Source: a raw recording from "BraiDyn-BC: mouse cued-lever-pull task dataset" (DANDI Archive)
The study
An open dataset linking wide-field calcium imaging of the mouse neocortex to behaviour. Twenty-five mice were trained over 15 sessions to pull a lever for water after a tone; they were also imaged at rest and, under anaesthesia, during sensory stimulation.

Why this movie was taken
It is one of many recordings, not chosen for what it shows. Head-fixed awake female VG1-GC#87 (VGluT1-Cre::Ai162, 113 days), satiated, after training day 15: no tones or rewards, lever free to pull. GCaMP6s in excitatory neurons reports population activity, not single cells, through intact skull. Olfactory bulbs top, visual cortex bottom, left hemisphere left. Left panel: blue-excited fluorescence, fixed contrast. Right: blue minus violet dF/F against each pixel's 25th percentile in this clip, -10.3% (black) to +34.5% (white); some blood-flow signal may remain on vessels. An excerpt of 59.4 s, 199 frames about 0.3 s apart, each averaging 9 raw frames, so fast changes are blurred. Motion-corrected by the authors; no bleaching correction. No spatial scale. Sensors: lever pulls 10.5, 55.5, 58.4 s; licks 9.5-10.4, 38.7-38.9, 55.3-55.5 s; body movement (session average 1) about 3 at 8-12 s, 1.2 at 38-40 s, 1.5 at 56-58 s, otherwise below 1.

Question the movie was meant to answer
How does activity across the dorsal cortex vary over time and place in an awake resting mouse, and does it relate to spontaneous movement, licking or lever pulls?

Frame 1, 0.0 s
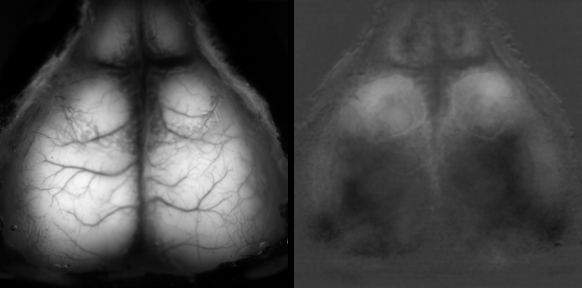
The dorsal cortex of an awake, head-fixed mouse lies under intact skull, with the olfactory bulbs in front, frontal and motor areas behind them, then somatosensory, retrosplenial and visual cortex. Its VGluT1 excitatory neurons carry GCaMP6s, which brightens when spiking and synaptic input raise calcium, so each pixel pools many cell bodies, dendrites and axons. Long-range, callosal and thalamic connections couple these areas, and arousal and movement are known from other work to shift activity across much of this sheet. With no tones or rewards and a satiated animal, the recording asks which patterns arise spontaneously and which accompany movement, licking or pulling.

At this moment the mouse is quiet by its sensors, yet its frontal cortex is active: both frontal poles, probably secondary motor cortex including the anterolateral region, sit roughly 10-15% above their baseline. Parietal, somatosensory and much of visual cortex lie slightly below theirs, while the lateral margins are mildly raised. The near mirror symmetry suggests shared or callosally coupled drive. Whether this is internal activity, the tail of an earlier event or small unmeasured face movements cannot be told from one frame. Thin curved lines follow vessels and probably reflect residual blood-flow signal.

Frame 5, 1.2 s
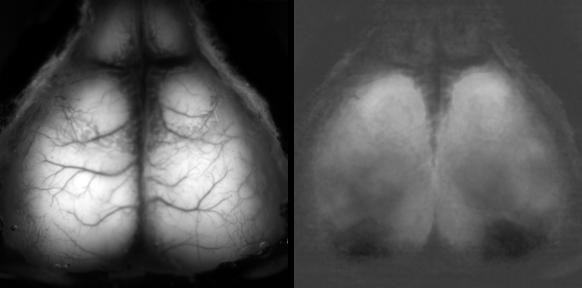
Activity in the excitatory network spreads from a mainly frontal pattern to most of the dorsal cortex in about a second, without a recorded lick, pull or strong body movement. For the first 0.6 s the frontal areas strengthen and the signal extends back along the lateral, probably face-related somatosensory, margins, while visual cortex sinks further below its baseline. Between 0.6 and 0.9 s retrosplenial cortex rises on both sides of the midline, and by 1.2 s the parietal and somatosensory areas between have largely risen too, leaving posterior visual cortex lowest.

The frontal, then midline-posterior order fits a spontaneous wave through long-range cortical connections, but staggered thalamic or neuromodulatory drive would look similar. The bilateral match favours shared or callosal coupling. Small whisker or face movements remain possible. Anterolateral frontal cortex climbs from about 14% to 21% over these 1.2 s, so its excitatory cells are still being driven and the signal is not just slow GCaMP6s decay. The visual dip could be reduced firing or imperfect blood-flow correction.

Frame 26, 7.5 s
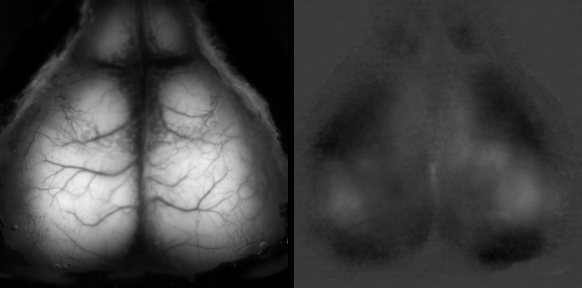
The cortex moves through a series of distinct bilateral patterns and then falls quiet, all before the recorded movement and licks begin. At 1.5 s paired lateral patches, probably barrel cortex, rise to about 15-17% together with medial frontal motor cortex at about 20%, then weaken within 0.6 s. That pairing would fit whisking, which the listed sensors do not report, but an internally generated sensorimotor pattern is equally possible.

The frontal poles stay active until about 3.9 s, as retrosplenial activity fades and returns and paired patches emerge in lateral and more medial parietal cortex, probably somatosensory face and trunk or limb areas. Frontal cortex drops to about 7% at 4.2 s but is back at 15-18% by 4.5-4.8 s, which slow GCaMP6s decay cannot explain. Posterolateral patches then peak near 5.4 s with a broad medial strip; they lie behind those of 1.5 s, probably in posterior barrel or adjoining higher visual cortex.

By 7.5 s only weakened posterolateral patches remain, while anterolateral frontal and visual cortex lie below baseline. Withdrawal of shared excitatory drive, or local inhibition, could produce this, though blood-flow residue may deepen the dips. Both hemispheres follow the same sequence with unequal strength, so their coupling is close but not exact.

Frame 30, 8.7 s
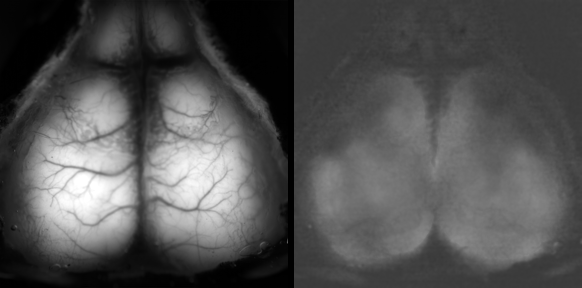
As body movement begins, the cortex goes from quiet to broadly active, starting in a sensorimotor circuit and spreading to posterior areas. Medial frontal cortex begins rising at 7.8 s; by 8.1 s it and lateral patches, probably whisker motor and barrel cortex, are strongly active on both sides, while visual cortex is at its lowest. Retrosplenial cortex follows at 8.4 s, and by 8.7 s parietal and visual cortex have joined as the first foci fade.

The early pairing repeats that of 1.5 s, when little body movement was recorded, so it probably reflects whisking or a shared sensorimotor drive. The later spread fits arousal-linked input; cholinergic and noradrenergic axons across the dorsal cortex are known to be active together during movement bouts (PMC10238096). Movement feedback is the alternative. The visual reversal, from about -10% to +10% within 0.6 s, is fast for blood flow alone, favouring renewed excitatory activity. Anterolateral frontal cortex stays near baseline, and licking starts only at 9.5 s. The coarse movement timing cannot show whether cortex leads.

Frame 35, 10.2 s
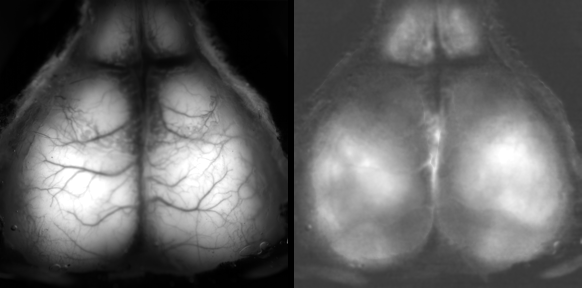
Activity now concentrates in limb, trunk and whisker-related somatosensory and adjoining parietal cortex as vigorous body movement continues and licking begins. These areas strengthen from 9.0 s, before the first recorded lick, so licking alone cannot explain them. The right hemisphere leads with a broad response, while the left shows separate patches until they brighten and partly merge at 10.2 s, when right somatosensory cortex approaches 30% or more. Sensory feedback from moving limbs, plus arousal, is the likeliest drive; the asymmetry may reflect uneven body movement.

Medial frontal cortex has faded and anterolateral frontal cortex stays comparatively weak, so these few licks recruit no large frontal response here. The lever pull comes only at 10.5 s, but ongoing movement prevents reading this as specific pull preparation. The olfactory bulbs also rise, strongest around 9.9 s, perhaps through sniffing-driven mitral and tufted cells. The midline signal follows the venous sinus and its branches and fluctuates between frames, suggesting blood-volume or motion residue rather than retrosplenial activity.

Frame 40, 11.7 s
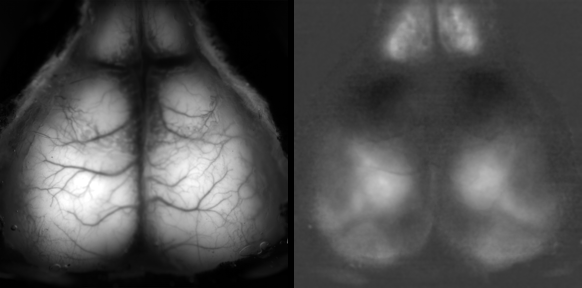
The movement-related response peaks and then contracts into a smaller, more symmetrical network. Right lateral somatosensory cortex is strongest at 10.5 s, at the recorded pull; the left limb-trunk region peaks about 0.3 s later, while the right shrinks to a lateral focus, perhaps forelimb or face. The strong activity was under way before the pull, so the pull may add limb feedback to an ongoing movement bout rather than start the response.

From 11.1 s the lateral areas fade quickly, with licking over, leaving paired medial patches, probably hindlimb-trunk and parietal cortex, and a band curving toward the barrel-visual border. Continuing posture or leg movement could sustain them. Their gradual dimming also allows for slow GCaMP6s decay.

Anterolateral frontal cortex falls below baseline on both sides by 11.7 s, suggesting withdrawn excitation or local inhibition, though delayed blood-flow residue could contribute. The olfactory bulbs brighten again as cortex declines, so their drive is partly separate, possibly sniffing.

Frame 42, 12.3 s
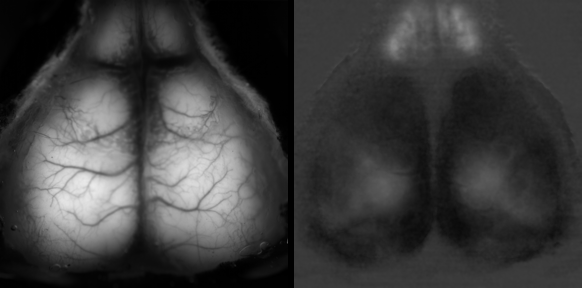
The cortex shuts down almost everywhere as the movement bout ends, within about 0.6 s. The paired limb-trunk and parietal patches fade together to only slightly above baseline. Visual cortex is weakly active until 12.0 s, then drops below baseline, as do retrosplenial and medial frontal cortex beside the midline. The separate anterolateral frontal dip softens at 12.0 s before merging into this wider low state, so it preceded the general decline.

Loss of movement feedback and of shared arousal-related drive would lower excitatory firing across areas at once, with GCaMP6s calcium decay probably setting how fast the last patches fade. The breadth and depth of the drop also suit blood-volume increase after movement, imperfectly removed by the violet correction, so sub-baseline values do not prove active inhibition.

The olfactory bulbs dim only modestly and stay well above baseline, strongest laterally, supporting a partly separate drive, possibly continued sniffing.

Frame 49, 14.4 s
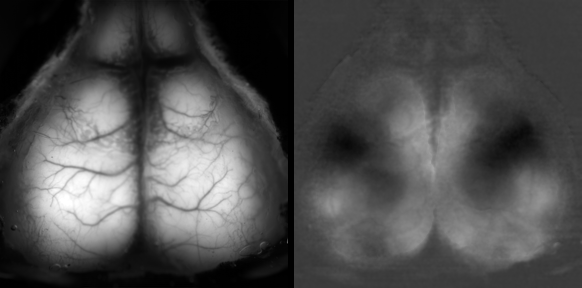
The cortex passes through a brief near-global low state after the movement bout, then reactivates region by region. Both hemispheres sink to about 10% or more below baseline by 12.9 s, with the limb-trunk patches least affected. Frontal cortex begins to lift at 13.2 s, and its anterolateral part leads, reaching baseline by 13.5 s. By 13.8 s midline cortex has recovered too while somatosensory cortex stays low; right posterolateral visual cortex then rises at 14.1 s. By 14.4 s medial motor, retrosplenial and visual cortex are active on both sides, leaving lateral forelimb-face areas lowest.

Frontal recovery of over 10% within about 0.6 s is fast for blood-volume clearance alone, so a synchronous pause in excitatory firing followed by renewed drive is likely; blood residue may deepen the trough. Paired posterolateral patches join at 14.4 s, but they lie at the posterior edge of probable barrel cortex, as at 5.4 s, and the active retrosplenial and visual cortex makes this only a partial repeat of the barrel-medial motor pair. The olfactory bulbs had lost most of their elevation by 12.6 s, along with the cortex, perhaps as sniffing subsided, and do not rejoin the rebound.

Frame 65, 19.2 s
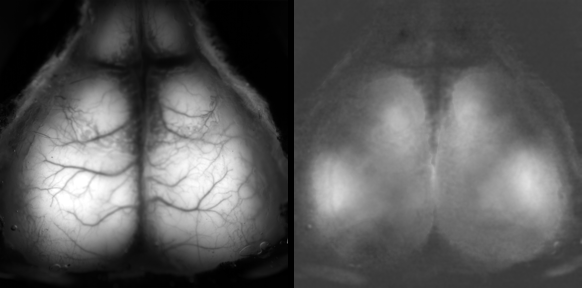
The resting cortex alternates between two bilateral networks with no recorded licks, pulls or strong body movement. By 15.3 s the posterolateral and medial motor activity has given way to anterolateral frontal and posterior visual-retrosplenial activity. At 15.9 s the posterior areas stay active while lateral somatosensory cortex falls below baseline, reaching about -8% at 16.2 s, and the frontal signal weakens. Anterolateral frontal cortex is raised again at 16.8 s, and by 17.7 s a modest elevation covers most of both hemispheres.

The sensorimotor pair then emerges at 18.0 s and stands out at 18.3 s as visual cortex dips, growing until probable barrel cortex reaches roughly 25% at 19.2 s with medial motor cortex near 20%. This repeats the pairing of 1.5 and 8.1 s, so it does not require strong body movement. Whisker motor cortex receives dense input from whisker somatosensory cortex and helps start whisking (PMC5196025), which would favour joint activation, with whisking or internal drive as the trigger. The olfactory bulbs stay near or slightly below baseline, giving no sign of the bulb response seen during the movement bout.

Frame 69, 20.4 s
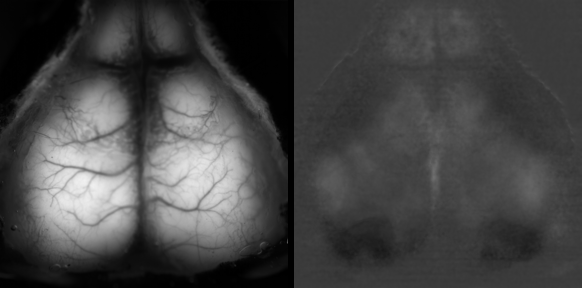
The barrel-medial motor network holds for about 0.6 s, then loses its drive along with most of the cortex. The paired foci weaken at 19.5 s as parietal cortex between them dips, and a broad bilateral rebound follows at 19.8 s. By 20.4 s most areas have fallen close to baseline, leaving only faint barrel and medial frontal activity, while lateral frontal cortex is slightly below.

This fall is about as fast as the one at 12.3 s but follows no strong recorded body movement, so such shutdowns do not require a movement bout to end. Withdrawal of shared thalamic or neuromodulatory drive is likely, perhaps as whisking stops, with GCaMP6s decay shaping the fading foci.

Posterior visual cortex drops furthest, as paired, fairly sharply bounded regions. That boundary favours an area-specific fall in excitatory activity, through lost input or local inhibition, over diffuse blood-volume change, without excluding it. The olfactory bulbs rise modestly as cortex declines, again suggesting partly separate drive.

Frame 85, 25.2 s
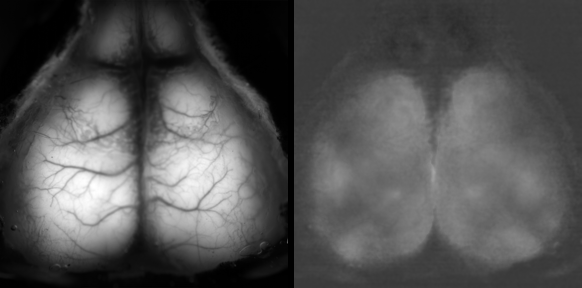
The cortex swings between broad activation and low states roughly every one to two seconds, with no recorded lick, pull or strong body movement. The fall that ended the last network bottoms at 20.7 s; most areas are raised at 21.3 s, near or below baseline from 21.9 to 22.2 s with posterior visual cortex at about -10%, and raised again at 22.8 s. Such common rises and falls suggest fluctuating arousal or thalamic drive, though blood-volume residue may deepen the troughs.

Within this cycling, the probable barrel-medial motor pair appears briefly at 21.0 s, returns at 22.5 s while visual cortex is still low, weakens at 23.1-23.7 s and strengthens at 24.0-24.3 s. Paired parietal or trunk-limb regions between the two foci dip just below baseline at 23.7 s and are still close to it at 24.3 s, when barrel and medial motor cortex stand at 14-19%. A purely global change cannot explain this; local inhibition or missing input is possible. By 25.2 s those regions have risen, with small paired bright patches, and posterior visual cortex has joined as the barrel foci fade, resembling the spread at 8.7 s but without its movement bout. The olfactory bulbs stay slightly below baseline, outside the cortical rise.

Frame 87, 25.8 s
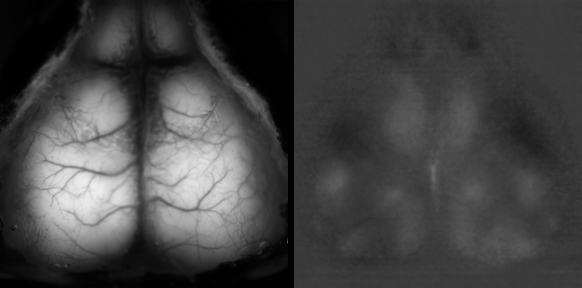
The broad activation collapses within about 0.6 s, exposing a set of paired local foci that hold out longer than their surroundings. Lateral frontal and anterior lateral somatosensory cortex, probably mouth and forelimb areas, lose activity first and are slightly below baseline on both sides by 25.8 s. Meanwhile the small parietal or trunk patches hold near 11-13% at 25.5 s as cortex around them dims. Uniform GCaMP6s decay would not produce this, so these patches probably receive continuing local or thalamic excitation.

By 25.8 s the parietal patches, the probable barrel foci and medial frontal cortex have all dimmed but remain about 4-5% above baseline, as does right visual cortex, while left visual cortex is nearly at baseline. The fall resembles those at 12.3 and 20.4 s in speed, again without recorded strong movement, but it stops near baseline and leaves this set of separate areas weakly active. Withdrawal of shared drive thus probably leaves different areas active from one cycle to the next. The olfactory bulbs stay slightly below baseline.

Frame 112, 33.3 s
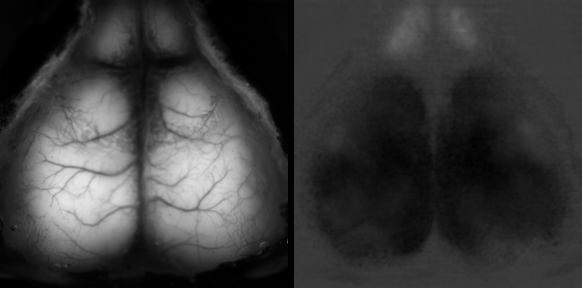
The cortex shifts from visual to limb-face-centred activity before entering its deepest shutdown since about 12.9 s, with no recorded licks, pulls or strong movement. By 27.0 s paired posterior visual areas rise strongly and parietal-somatosensory cortex more moderately, while anterolateral frontal cortex falls below baseline. Visual cortex peaks near 25% at 27.6 s. Frontal and lateral somatosensory cortex sink to about 5-7% below baseline by 29.1-29.4 s, rebound briefly, and settle near baseline, yet visual cortex remains weakly raised until 30.9 s, more on the left. The same indicator dims faster elsewhere, so calcium decay alone is unlikely; continuing visual thalamic input, eye movement or arousal could sustain it.

From 31.5 s anterior somatosensory cortex, probably forelimb and mouth areas, brightens, reaching about 16% at 32.1 s with lateral frontal cortex, around comparatively inactive, probable barrel regions. The load sensor rises slightly at 32-34 s, still below its session average, so small paw or mouth movements could provide the drive. By 33.3 s nearly all cortex is below baseline, consistent with lost shared excitation, perhaps deepened by blood-volume residue.

The olfactory bulbs brighten at 28.2 and 32.1 s and remain raised through this shutdown. Their activation therefore needs no strong movement bout, leaving sniffing as a plausible, unmeasured drive.

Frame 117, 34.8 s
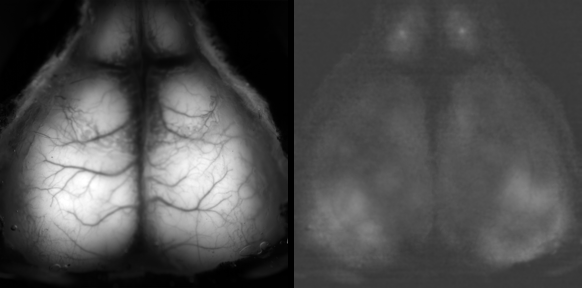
The cortex comes out of its shutdown in two steps: a near-global release, then reactivation that begins in visual cortex. By 33.6 s most areas have climbed back close to baseline. A 0.3 s recovery is too fast for blood-volume clearance alone, so shared excitatory drive has probably returned. Posterior visual cortex then rises above baseline, right first and both sides by 33.9 s, and its activity extends laterally by 34.2 s.

Meanwhile paired limb-trunk somatosensory regions sink again, most on the right, and stay low at 34.5 s while frontal and lateral cortex recover around them, which points to local inhibition or missing thalamic input. By 34.8 s they have rejoined, and probable barrel cortex brightens with a faint medial motor strip, echoing the earlier whisker-related pair. At 13.2 s recovery began frontally, so the restart site varies.

The olfactory bulbs stay raised throughout, now with a small focus on each side, possibly active glomeruli.

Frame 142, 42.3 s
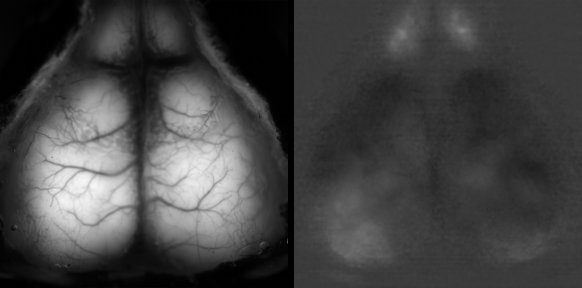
The cortex passes through a smaller movement-related response that centres on limb cortex while visual cortex stays active around it. A broad rise at 36.0 s, strongest in lateral somatosensory cortex, gives way by 37.2 s to posterior visual and medial parietal activity. From 38.1 s paired oblique bands brighten, probably forelimb-to-hindlimb somatosensory cortex, and they peak above 20% in the forelimb part at 38.7 s, around the licks and weak body movement. Limb or posture feedback is the likely drive, since the bands were building before licking began.

By 39.9 s these bands have weakened, while probable barrel and anterolateral frontal cortex lie below baseline on both sides. Barrel cortex thus sits out this response, unlike the earlier barrel-motor episodes, suggesting missing whisker input or local inhibition. Visual cortex outlasts the rest but is weaker and mostly left-sided by 42.3 s, so callosal coupling does not enforce equal activity.

The olfactory bulbs are near baseline at 37.8-38.1 s, then brighten by 39.0 s, while the limb bands are still strong, and stay bright to 39.6 s as the cortex fades. They brighten again at 41.4-41.7 s during a slight general cortical rise and are still raised at 42.3 s. This fits a separate drive such as sniffing, engaged shortly after the limb response.

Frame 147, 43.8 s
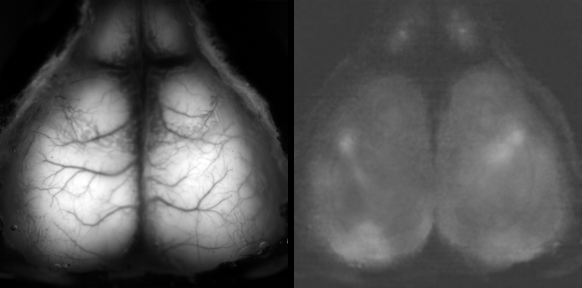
The cortex climbs out of another low state in a roughly front-to-back order, reaching broad bilateral activation with no recorded lick, pull or strong movement. Anterolateral frontal cortex recovers first, between 42.6 and 42.9 s, while retrosplenial and right visual cortex sink; right visual cortex is lowest at 43.2 s, as the left weakly persists. At 43.5 s medial and parietal cortex rise around still-low lateral regions, probably barrel cortex. By 43.8 s these have joined, within 0.3 s, which favours renewed shared excitation over blood-volume change alone.

On top of this rise, paired foci brighten in probable forelimb somatosensory cortex, larger on the right, resembling part of the 38.4 s limb bands. Small paw or posture adjustments could drive them, as could internal activity. Left visual cortex again exceeds the right. The sequence resembles the frontal-first recovery at 13.2 s rather than the visual-first one at 33.9 s.

The olfactory bulbs dim to about 2% by 42.9 s, while the cortex is still low, and hold at about 2-3% as it rises, consistent with partly separate drive.

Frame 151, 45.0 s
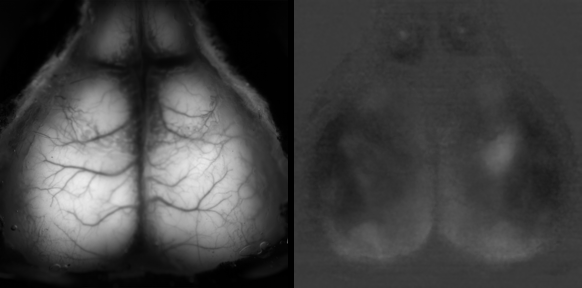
The cortex loses its broad activation within about 0.6-0.9 s, but right forelimb-region somatosensory cortex stays active, with no recorded lick, pull or strong movement. Right visual cortex first catches up with the left at 44.1 s, as both limb foci reach their peak, the right near 18%. General activity falls by 44.4 s. Lateral cortex, probably barrel and face areas, is below baseline on both sides by 45.0 s, while retrosplenial and visual cortex stay weakly raised.

The left limb focus fades to baseline, while the right loses mainly its lateral end and remains roughly 7-8% raised in the same place. The same indicator decays on both sides, so the right probably has continuing input, perhaps from a small left-paw adjustment, though a local cortical or thalamocortical loop could also sustain it. Lost whisker input or local inhibition could deepen the lateral dip.

The olfactory bulbs now fall with the cortex, leaving only small probable glomerular foci, so they do not consistently oppose cortical activity.

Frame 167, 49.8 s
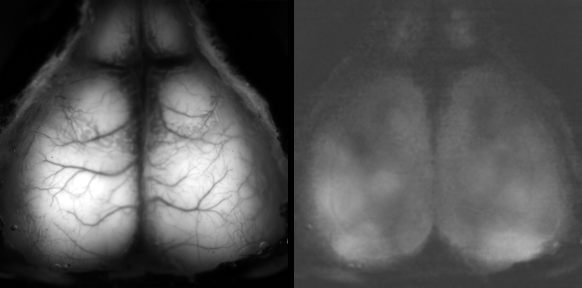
The cortex moves from a limb-visual pattern to a frontal one through a posterior shutdown, then reactivates broadly, with no recorded lick, pull or strong movement. By 45.9 s the left forelimb region has rejoined the right, so the asymmetry at 45.0 s was brief. Both foci extend toward hindlimb-trunk cortex by 46.5 s, with probable barrel cortex low, as in the 38.4 s response; small posture adjustments could drive them.

By 47.4 s posterior cortex has fallen to about 10% below baseline, but anterolateral frontal cortex is active. It strengthens by 48.9 s as limb-parietal cortex sinks again, so it probably receives its own thalamic or recurrent drive. In other work this region helps plan licking, but here it is active without recorded licks.

By 49.8 s renewed shared excitation probably lifts both hemispheres, strongest in left barrel and right visual cortex. The olfactory bulbs rise with the limb pattern, fall during frontal activity and rise modestly again, so their relation to cortex varies.

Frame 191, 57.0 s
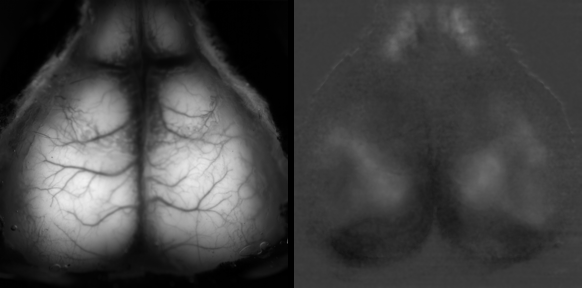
The cortex goes from visual-midline activity to a limb-centred response around a lick and lever pull. By 51.0 s posterior visual and retrosplenial cortex brighten, staying near 20% or more to about 52.2 s apart from a dip at 51.9 s, while anterolateral frontal cortex remains only a few percent above baseline and anterior somatosensory cortex slips just below it at 52.2 s. The whole pattern weakens by 53.4 s. Visual and retrosplenial cortex rise again from 54.6 s to about 25% at 54.9 s, with anterolateral frontal cortex up modestly, before the recorded licks; frontal activation without licks at 47-49 s argues against reading this as specific preparation.

Forelimb cortex joins at 55.2-55.5 s as licking and the pull occur. By 55.8 s oblique forelimb-to-hindlimb bands and lateral, probably face, areas are strongly active around less active barrel cortex, as at 38.4 s. Limb and mouth feedback is the likeliest drive. By 57.0 s the bands persist faintly, while visual and retrosplenial cortex lie below baseline although movement is recorded over this period, so movement alone does not keep them active; lost input, local inhibition or blood-volume residue could contribute. The olfactory bulbs brighten with this response, peak at 56.1 s and outlast it, again suggesting sniffing.

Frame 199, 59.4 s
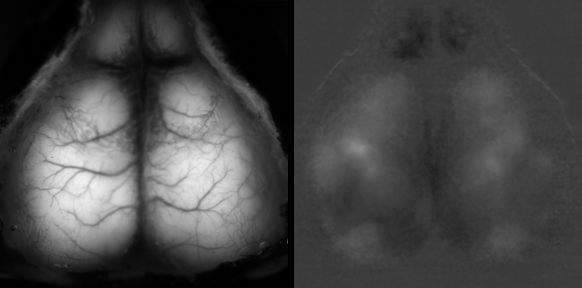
The cortex goes through another near-global low state, then reactivates around the last lever pull. Medial frontal and barrel regions lie slightly below baseline at 57.3 s while limb-trunk patches persist. By 57.9 s these have largely faded and visual cortex is near -10%, within a two-second period of above-average movement, so movement does not prevent loss of shared drive; blood-volume residue may deepen the trough. Frontal cortex never falls far, and right visual cortex starts to recover at 58.2 s, about when the lever is pulled (58.4 s). At 58.5 s frontal and limb areas are rising, but the frame averaging cannot show whether this leads the pull.

By 59.1 s oblique limb bands return with a compact focus in probable left forelimb cortex, about 10% raised, which persists at 59.4 s as the bands fade. This mouse was trained to pull with the right paw, so feedback from that paw would fit. Pulls in its earlier task recordings were followed by about equal activity in both forelimb areas, however, so the one-sided focus may reflect a later paw adjustment instead. Lateral visual patches recover on both sides.

The olfactory bulbs fall from raised to below baseline as cortex recovers, again suggesting separate drive, perhaps reduced sniffing.

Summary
Excitatory neurons across the dorsal cortex, coupled through long-range, callosal and thalamic connections, formed changing, mostly bilateral patterns over seconds. At 0.0 s frontal cortex was active; at 1.5 s probable barrel and medial motor cortex were active together, a pairing that recurred at 8.1, 18.0-19.8, 21.0, 22.5 and 24.3 s. The strongest movement bout recruited limb-trunk, parietal and whisker-related cortex at 8.7-11.7 s, before a near-global low at 12.6-13.2 s. Shallower lows followed at 20.7, 29.1, 33.3, 47.4 and 57.9 s, with or without strong movement, and some falls, as at 25.8 s, stopped near baseline. Recovery began frontally at 13.2 and 42.6 s, but in visual cortex at 33.9 s. Limb bands accompanied weaker movement at 38.4 s and licking and pulling at 55.8 s, and appeared at 32.1 and 46.5 s with below-average movement. Visual-retrosplenial cortex dominated near 52.2 s during rest. Shared arousal-related or thalamic drive, shaped by local input and inhibition, probably produced these shifts; GCaMP6s decay and blood-flow residue limit their interpretation.

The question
Partly answered. The variation over time and place is clear: frontal (0.0 s), broad (25.2 s) and left visual-dominated (42.3 s) patterns all occurred without recorded strong movement, as did a near-global low (33.3 s). Movement is related to activity but not required for it: limb-trunk cortex responded most strongly at 10.2-11.7 s and again at 38.4 and 55.8 s, while the barrel-medial motor pair recurred mostly at rest. Outside the big bout, limb activity followed the load sensor only weakly. Licking and pulling cannot be separated from movement, because all three lever pulls fell within or near movement bouts. Limb activity preceded licks at 9.0 and 38.1 s, and frontal activity occurred without licks at 47-49 s. Three pulls, 0.3 s averaging and unmeasured whisking or paw movement prevent firm claims about cause or order.

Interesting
First, the olfactory bulbs brightened with movement at 11.7 s, yet stayed raised during cortical lows at 33.3 and 42.3 s. They tended to follow the limb pattern by about 0.3-0.6 s and tracked the load sensor even without the strongest bout, so sniffing during small movements could drive them; bulb output neurons are known to follow the sniff rhythm even without odour (PMC7378796). The uncorrected fluorescence shows the same rises, so the blood-flow correction did not create them. I am confident of the partial independence here, but not of the cause, and in another resting mouse bulbs and cortex rose and fell together. Record respiration, and block airflow through the nostrils.

Second, near-global lows restarted from different areas, frontal or visual. This may mean that shared drive returns while local excitability or input sets the restart site. I am moderately sure of the variation, but few cycles were seen. Pair faster imaging with pupil, electrical and thalamic recordings, and quantify onset order over many sessions.

Third, parietal or trunk-limb cortex dipped just below baseline at 23.7 s and stayed close to it at 24.3 s, while probable barrel and medial motor cortex stood at 14-19%. Local inhibition or lost input could cause this; the spatial contrast is convincing, the mechanism uncertain. Image interneurons alongside whisker video, map areas by sensory stimulation, and silence local inhibition optogenetically.

